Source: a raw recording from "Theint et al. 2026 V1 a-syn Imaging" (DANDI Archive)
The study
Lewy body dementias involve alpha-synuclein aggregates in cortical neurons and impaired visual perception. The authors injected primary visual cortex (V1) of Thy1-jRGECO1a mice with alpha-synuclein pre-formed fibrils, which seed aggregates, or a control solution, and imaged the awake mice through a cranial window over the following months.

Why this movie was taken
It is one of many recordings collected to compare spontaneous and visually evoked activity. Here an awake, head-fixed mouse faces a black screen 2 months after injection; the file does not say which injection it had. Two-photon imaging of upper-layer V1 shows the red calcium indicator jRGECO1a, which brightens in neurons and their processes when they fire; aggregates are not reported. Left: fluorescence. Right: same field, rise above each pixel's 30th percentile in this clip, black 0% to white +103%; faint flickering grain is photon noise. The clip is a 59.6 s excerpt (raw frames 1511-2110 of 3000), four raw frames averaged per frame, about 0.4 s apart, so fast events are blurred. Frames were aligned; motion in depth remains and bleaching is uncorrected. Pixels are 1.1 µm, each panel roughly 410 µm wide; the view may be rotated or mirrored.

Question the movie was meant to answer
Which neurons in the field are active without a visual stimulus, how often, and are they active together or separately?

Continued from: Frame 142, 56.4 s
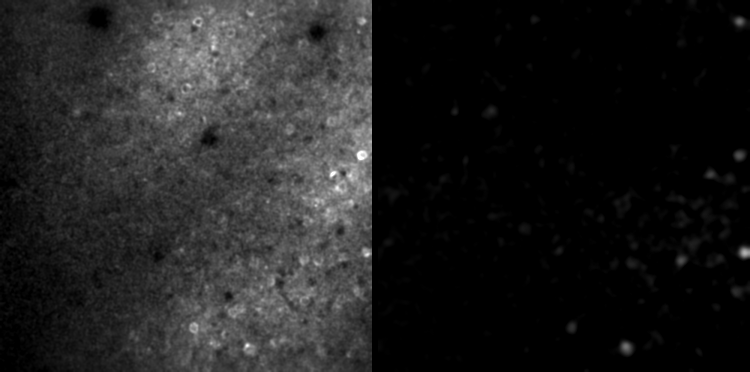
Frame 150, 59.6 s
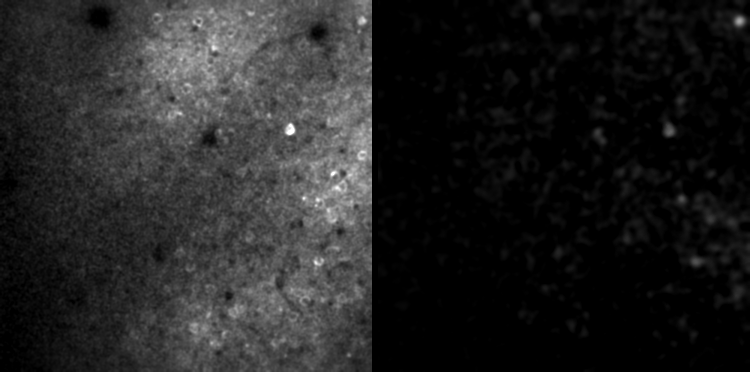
The network ends the clip much as it began, with separate neurons taking turns over a modest neuropil recovery. The lower-right edge neuron dips by 56.8 s, strengthens again by 57.6 s, then falls stepwise to near baseline by 58.4 s, consistent with another burst followed by calcium clearance.

As it falls, a neuron about 175 µm away near the right edge leads. It is faintly raised at 58.0 s, saturates the display at 58.4 s and fades over the next two samples, the expected course of one short burst. A cell roughly 60 µm from it was already raised at 57.6 s and peaks with it at 58.4 s, so they did not start together but may share some drive.

The central very bright cell recovers from its faint ring by 57.6 s, drops out at 58.0 s, fires clearly at 58.8 s and is only moderately raised now. The upper-right corner cell stays raised nearly throughout, suggesting sustained firing.

Across this minute, activity is mostly staggered and individual, with occasional loose co-activation that depth shifts prevent me from counting precisely.

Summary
Recurrent, thalamic and arousal-related inputs can keep awake V1 active without visual stimulation. Spikes admit calcium, which jRGECO1a binds; brightness falls as calcium is cleared, halving in 0.1-0.2 s in Thy1 mice (PMC6181368). Here, small, changing sets of neurons brightened in brief episodes separated by near-silence (4.0, 12.8, 41.2, 53.6 s). At 11.2 s the central very bright cell and its touching neighbour fired together, yet at 16.4 and 18.4 s they fired separately. Two low-field neurons saturated together at 26.0 s, and two lower-right neurons at 44.8 s, each pair with different time courses. The lower-right edge neuron fired at 11.2 and 38.4 s and in repeated bursts between 48 and 58 s, sometimes while neuropil fell.

Broad rises were brief. Those at 21.6, 36.4, 38.0 and 46.4 s came with lasting changes in rings and gaps, so tissue movement in depth probably contributed; those at 5.6, 12.0 and 54.8 s left the anatomy as it was. By 59.6 s few cells were active. Local synaptic drive and inhibition probably select which neurons fire; neither was measured.

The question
Largely answered for this minute. About 170 neurons rose clearly (over 30% above surrounding neuropil) at least once, three quarters of them only one to three times; the central very bright cell was among the most frequent. Usually about five were up in any 0.4 s sample, and never more than about 15. Independent firing is best shown at 4.4, 18.4 and 55.6 s, looser co-activation at 5.6, 12.0, 26.0 and 54.8 s. The number active together varied more than if each cell kept its own timing, and still did, more weakly, when broad rises were left out. So firing is mostly separate with a modest shared component. Depth shifts may add false members and 0.4 s averaging hides fast order. The movie cannot show any synuclein effect.

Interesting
1. Both very bright, evenly filled cells later appear as rings: the right-edge cell is filled at 0.0 s but a ring at 29.6 and 59.6 s, and the central one is a faint ring at 17.2 s. High cytoplasmic calcium that clips the display, or focal depth, explains this better than indicator in the nucleus, which jRGECO1a's export signal opposes (PMC4846379). Fairly sure. A z-stack with a nuclear label would test this.

2. Firing shifts between cells over tens of seconds. The lower-right edge neuron is active mostly after 48 s, whereas the upper-field cell beside a small dark gap fires repeatedly until about 17 s and seldom later. The edge neuron was already visible firing at 11.2 s, so focus alone does not reveal it late; excitability or input may drift. Firing is fairly sure, the drift uncertain. All 3000 frames, with a calcium-independent label to track depth, would help.

3. Some broad neuropil rises coincide with depth shifts and others do not. Movement may accompany arousal-related drive, or create some rises optically. Undecided. Pupil and locomotion records plus volumetric imaging could separate these.

